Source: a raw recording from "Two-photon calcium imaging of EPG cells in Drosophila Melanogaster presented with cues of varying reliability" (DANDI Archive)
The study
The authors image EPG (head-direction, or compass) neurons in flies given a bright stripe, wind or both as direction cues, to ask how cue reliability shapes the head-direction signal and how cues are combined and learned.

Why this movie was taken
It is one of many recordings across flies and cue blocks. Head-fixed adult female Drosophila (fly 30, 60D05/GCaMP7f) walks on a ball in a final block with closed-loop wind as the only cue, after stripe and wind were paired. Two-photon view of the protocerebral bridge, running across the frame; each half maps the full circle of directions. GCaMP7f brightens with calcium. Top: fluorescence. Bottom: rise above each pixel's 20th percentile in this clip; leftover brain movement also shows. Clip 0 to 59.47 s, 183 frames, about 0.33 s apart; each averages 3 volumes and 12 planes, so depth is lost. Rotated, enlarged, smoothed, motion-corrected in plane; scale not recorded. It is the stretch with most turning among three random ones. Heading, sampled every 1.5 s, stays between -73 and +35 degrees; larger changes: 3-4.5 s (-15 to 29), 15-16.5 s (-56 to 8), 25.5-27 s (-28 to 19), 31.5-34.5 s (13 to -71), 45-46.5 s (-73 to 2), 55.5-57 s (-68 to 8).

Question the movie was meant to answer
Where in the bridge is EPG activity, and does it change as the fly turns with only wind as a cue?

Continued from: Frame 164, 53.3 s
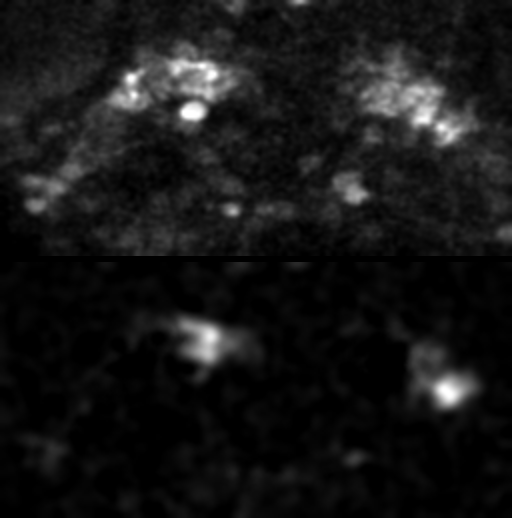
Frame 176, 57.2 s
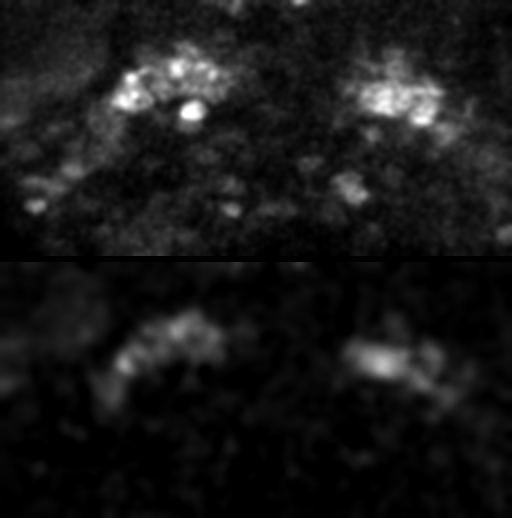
The compass holds the state it rebuilt at 53.3 s, edges further along, then rotates back as the fly turns. Until 55.9 s the EPG peaks stay near the midline of the longer arm and at the opposite outer edge, loosening only briefly at 54.6 to 54.9 s. As heading falls from -47 degrees at 54 s to -68 at 55.5 s, a second lobe strengthens still nearer the midline of the longer arm, repeating the pattern at 14.4 and 34.6 s, near -56 and -71 degrees. This supports a roughly stable map, although a similar lobe appeared at 37.3 s with heading sampled near -45.

At 56.5 s calcium appears nearer the midline of the opposite half while its outer-edge peak weakens. By 57.2 s that peak is a faint tail, and the longer arm's activity has spread outward. Heading goes from -68 to 8 degrees between 55.5 and 57 s, and every large increase so far has moved the bump this way, so PEN drive is probably the cause, though wind remains possible.

The longer arm lags and its old sites stay active, perhaps from GCaMP7f decay, averaging or unfinished inhibition. A diffuse rise outside the bridge hints at brain motion in depth, making its faint outermost extension uncertain.

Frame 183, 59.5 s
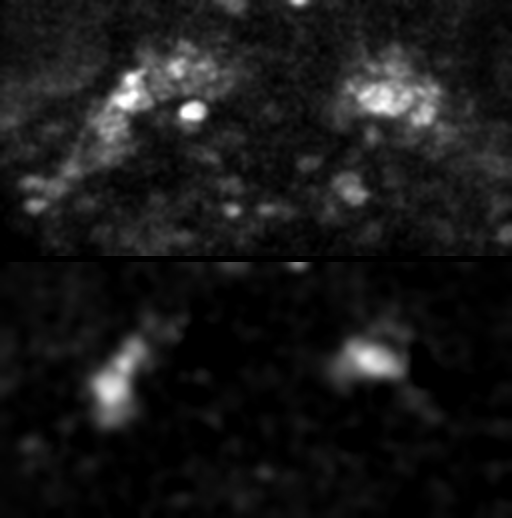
The compass first stalls in a weak, broad state, then completes the turn with one strong bump. From 57.2 to 57.8 s EPG calcium falls in both halves, while terminals near the midline of the longer arm stay weakly active. By 58.8 s a strong peak has grown further out along that arm, so the outermost extension doubted at 57.2 s was probably real activity. The opposite copy becomes compact and shifts toward the midline, again the heading-increase direction. By 59.1 s the former sites in both halves drop below their usual low level, and the new peaks keep strengthening.

The residue lasts over a second beyond the sampled turn, too long for GCaMP7f decay alone. Weak drive probably left inhibition unfinished until renewed walking or wind input strengthened the winners.

Across the clip, bump position follows heading in a consistent direction without the stripe, but these data cannot separate wind from self-motion.

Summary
EPG neurons form a ring attractor: in other work, recurrent excitation sustains one activity bump, broad inhibition silences competitors, and PEN input rotates it as the fly turns (PMC5440168). Here GCaMP7f shows the bump as two copies, one per bridge half, that shift the same way across the bridge. During heading increases, activity moved outward along the longer arm and toward the midline in the opposite half (3.3-3.9, 15.4-17.0, 25.2-26.1, 45.4-46.4, 49.7-50.3, 56.2-58.8 s). It moved the other way as heading fell (11.1-14.4, 20.3-21.9, 32.0-34.6, 49.0-49.7 and 51.6-53.3 s). Between moves, the bump often held its place while its strength changed. It dimmed at 6-9 s and was nearly lost at 40.5 s, both times while sampled heading was almost constant; across the clip, summed calcium was higher when heading changed more between samples (rank correlation about 0.7). At 17-20 s it was spread out rather than weak. Compact states often coincided with suppressed flanking terminals, consistent with broad inhibition.

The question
This movie answers the question largely. EPG activity sits midway and further out along the longer arm and nearer the midline opposite at higher headings (29.4 s, around 27-35 degrees). It sits near the midline of the longer arm and at the opposite outer edge at strongly negative headings (14.4 and 34.6 s, near -56 and -71 degrees). Both copies are caught in transition, broad and dim, at 46.4 s. Bump position follows heading with a correlation of about 0.86 and a delay of roughly 0.3-0.6 s, including GCaMP7f kinetics and averaging. A stripe-only recording from the same fly gives the same direction and a similar correlation (about 0.9), so tracking within this minute is not obviously worse without the stripe. The match is imperfect: at 16.5-18 s the bump stopped short of its usual place for 8-10 degrees. The movie cannot show whether wind or self-motion moves it. Sparse heading samples, about 110 degrees of range and slow imaging also prevent measuring offset or gain.

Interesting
1. The bump nearly vanished at 40.5 s, with heading steady near -30 degrees, then returned as turning resumed. Movement-related drive may set its strength, and hidden EPG activity, synaptic memory or wind could preserve the estimate. I am confident of the dip and recovery, but not the cause; the same link to turning was not evident in the stripe recording. Remove or rotate the wind during dips while tracking walking speed.

2. Old and new peaks often coexisted, and the bump tended to hold, spread and then switch within about 0.7 s, even when heading changed gradually (46.5-49.7 and 51-53.3 s). The network may hand activity between competing sites rather than sweep smoothly. Confidence is moderate to low: averaging, dim glomeruli between the sites and GCaMP7f decay could mimic handovers, and a similar switch occurs with the stripe, so it need not reflect a weak cue. Image the ellipsoid body faster with continuous heading, and weaken Delta7 output.

3. Spots beyond the longer arm's outer end stayed bright as the bump collapsed at 33.3 s, then faded until 39.5 s. They closely match the activity of mid-arm EPG terminals smoothed over about 4 s, so they are probably neurites or somata that follow those neurons slowly, not an independent source. Their identity is unknown. Use depth-resolved imaging, sparse labelling and a calcium-insensitive marker to exclude motion.

